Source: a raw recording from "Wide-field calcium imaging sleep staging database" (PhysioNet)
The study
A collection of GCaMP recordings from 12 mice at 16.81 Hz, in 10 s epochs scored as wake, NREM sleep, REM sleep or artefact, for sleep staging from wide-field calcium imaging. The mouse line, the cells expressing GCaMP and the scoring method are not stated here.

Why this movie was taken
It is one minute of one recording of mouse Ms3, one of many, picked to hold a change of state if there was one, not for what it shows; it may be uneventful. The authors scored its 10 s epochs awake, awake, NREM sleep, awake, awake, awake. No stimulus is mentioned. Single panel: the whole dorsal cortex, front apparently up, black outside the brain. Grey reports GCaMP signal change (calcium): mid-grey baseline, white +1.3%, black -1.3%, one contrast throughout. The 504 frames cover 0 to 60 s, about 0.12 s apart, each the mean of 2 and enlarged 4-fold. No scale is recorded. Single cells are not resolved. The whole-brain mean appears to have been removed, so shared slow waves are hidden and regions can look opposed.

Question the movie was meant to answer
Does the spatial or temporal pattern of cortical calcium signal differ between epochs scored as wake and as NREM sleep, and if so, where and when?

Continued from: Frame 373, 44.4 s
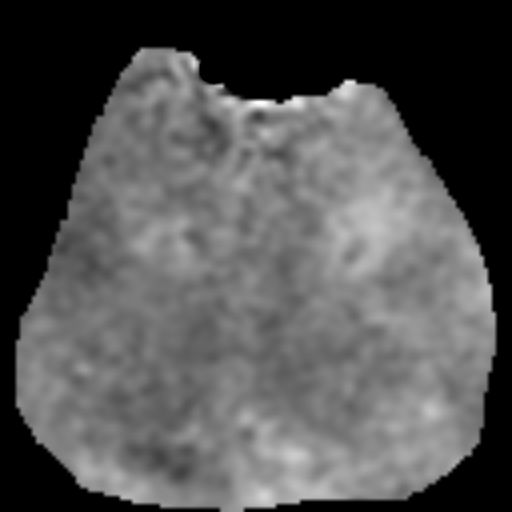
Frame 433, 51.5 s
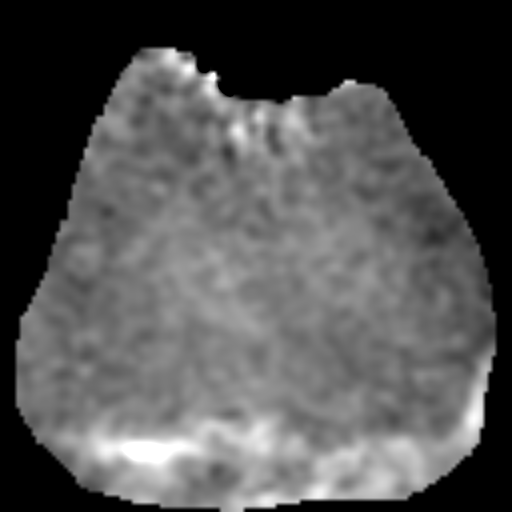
The waking cortex keeps a soft front-to-back opposition for about four seconds, lets it dissolve, then shifts to a medial-to-lateral contrast. Posterior and lateral cortex is low in the usual hemisphere from 44.7 s and deep at 45.6 s. At 45.7 to 45.8 s the lateral edge and posterior rim flare as a pair in probable anterior somatosensory cortex strengthens on both sides. This pair weakens but does not vanish by 46.8 s and is clear again at 47.4 to 48.2 s, now nearly equal in the two hemispheres, so shared callosal or thalamic drive need not favour one side. By 49.1 s only a small lateral patch remains in the usually lower hemisphere, ahead of a low band, and regions are nearly even by 50.3 s.

By 51.4 to 51.5 s lateral, probably somatosensory, cortex is low, mainly in one hemisphere, while central cortex is slightly raised. The lateral edge flares at 51.3 s and the posterior rim switches from dark on one side to strongly bright, favouring displacement or blood volume. Removing the mean would lower all cortex equally, so it cannot create this contrast; reduced lateral firing or movement near that edge could. Because the contrast is sharpest during the flare, movement is the simpler reading.

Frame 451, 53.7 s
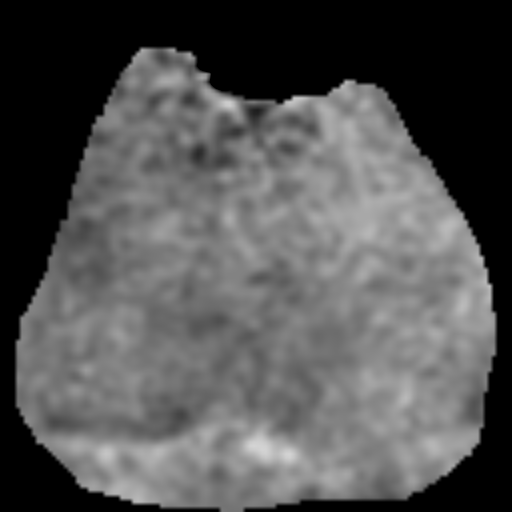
The cortex drops its medial-to-lateral contrast and rebuilds a front-to-back opposition that becomes increasingly one-sided, with the mouse still scored awake. The lateral dip is nearly gone by 51.9 s, together with the bright lateral edge, so displacement or blood volume probably contributed to that dip. From 52.2 s, probable anterior somatosensory and motor cortex rises in the same hemisphere, clearest at 52.6 s, while medial posterior cortex is mildly low on both sides. By 53.7 s this hemisphere is broadly raised from frontal to lateral cortex, whereas lateral somatosensory cortex opposite is low. Unequal firing could do this, showing that the hemispheres need not stay matched in waking.

The frontal midline darkens abruptly in branches at 53.3 s, and the posterior rim fades by 53.7 s as a dark band appears beside it on the lower side. Both favour vessels or slight displacement, which could exaggerate the asymmetry; uniform mean removal alone could not create it.

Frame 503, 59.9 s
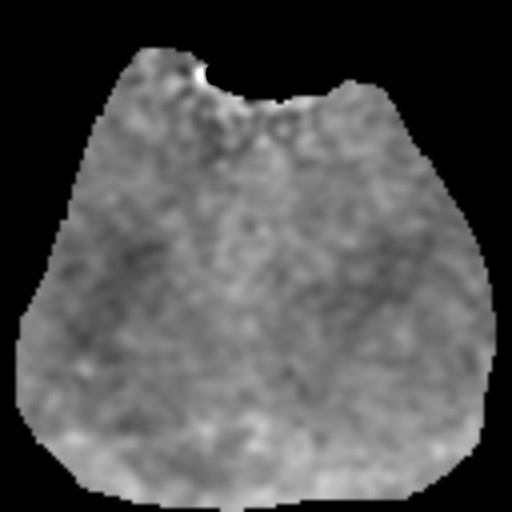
The cortex ends the minute, still scored awake, by swapping which somatosensory areas are active. The one-sided rise has shrunk to a lateral remnant by 54.8 s, when posterior medial cortex is low on both sides. Lateral somatosensory cortex of the other hemisphere, low until about 54.3 s, is slightly raised from 55 to 57 s, while central cortex is weakly low on both sides, most clearly near 55.8 s; contrast nearly vanishes at 56.8 s. Central somatosensory and parietal cortex then falls in both hemispheres from about 57.5 s, deeper opposite the earlier rise, and stays low to 59.9 s, when the partner lies more laterally and medial cortex is relatively high. Paired low zones away from the margins fit less firing through shared callosal or thalamic input. The posterior rim brightens slightly again at the end, so blood volume may contribute.

The frontal midline darkens in a branching, vessel-like shape at 54.8 s and mostly recovers by 57.9 s, favouring blood or displacement.

Across this minute, no regional pattern belongs only to the NREM epoch. Brief paired visual bursts occur only between 14.8 and 35.2 s, a span that includes the NREM epoch and parts of the waking epochs on either side; mean removal would hide shared slow waves.

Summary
The mouse's dorsal cortex worked as a set of linked areas whose GCaMP signal changed within about a second, often as mirror-image pairs, which fits shared callosal or thalamic drive. While scored awake, probable motor and anterior somatosensory cortex repeatedly rose as posterior cortex fell (2.9, 7.6, 12.4, 17.2 and, weakly, 41.0 s), often deeper in one hemisphere (10.0 s). Near-uniform signal came between (8.5, 19.3 s). Visual cortex broke this pattern with paired bursts of roughly 0.1 to 0.4 s at 14.8, 16.5 and 17.4 s while scored awake, 23.3, 23.6, 24.0 and 26.4 s while scored NREM, and 33.2, 33.6 and 35.2 s while scored awake again. The last three belonged to a broad posterior rise with frontal cortex low, the clearest reversal of the usual opposition. In the NREM epoch one somatosensory area also peaked (21.0 s), frontal and anterior somatosensory cortex dipped (24.7 to 25.3 s), and one visual area stayed mostly low from 26.5 s, returning to low at 32.0 s. Abrupt flares at the posterior and lateral margins (for example 4.4, 12.9, 21.5, 24.1, 42.6 and 51.3 s) probably reflect brain displacement or blood volume. With the mean removed, every rise or fall is relative.

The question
The movie answers a small part. No spatial pattern is confined to the NREM epoch: the waking opposition continued into it (19.7 to 20.9 s), and the one-sided visual low state returned at 32.0 s in scored wake. In time there is a hint. Visual signal at 1 to 4 Hz was stronger in the epochs from 10 to 40 s (0.06 to 0.08%) than in the first and last two (0.03 to 0.045%), and paired visual bursts were found only from 14.8 to 35.2 s. This span is wider than the NREM epoch, and its strongest part, at 33 to 35 s, was scored awake, so the scored states are not separated. In another recording of this mouse the same visual fluctuation was about twice as strong in the two NREM epochs as in waking, but in a third it did not differ. Drowsiness around the scored sleep would fit: other mesoscale imaging found an occipital-high, sensorimotor-low pattern alternating with its opposite in NREM and appearing in drowsy waking (PMC9653484). There is only one NREM epoch here, and mean removal would hide shared slow waves.

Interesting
1. Posterior cortex rose on both sides as frontal cortex fell at 33 to 35 s, after the scored return to wake, with no edge flare between 28.5 and 41.2 s. I am confident of the event, much less that it marks drowsiness. EEG, EMG and pupil video, with scoring in shorter epochs, would test it.

2. Visual cortex burst in pairs, three times about 0.35 s apart at 23.3 to 24.0 s. At 17.4 s a burst was followed by somatosensory activity in the same hemisphere, suggesting forward spread. I am confident of the bursts, but not of their cause. Recording in darkness, laminar recordings and silencing one hemisphere would separate visual input, thalamic drive and callosal drive.

3. Posterior and lateral margins flared together about a dozen times in both scored states. Some early flares followed frontal rises (7.9, 12.8 s), but across all of them frontal and posterior signals just beforehand did not differ from chance. I am moderately confident of displacement or blood volume, and find no consistent cortical lead. Simultaneous EMG, image registration and a calcium-insensitive channel would test it.

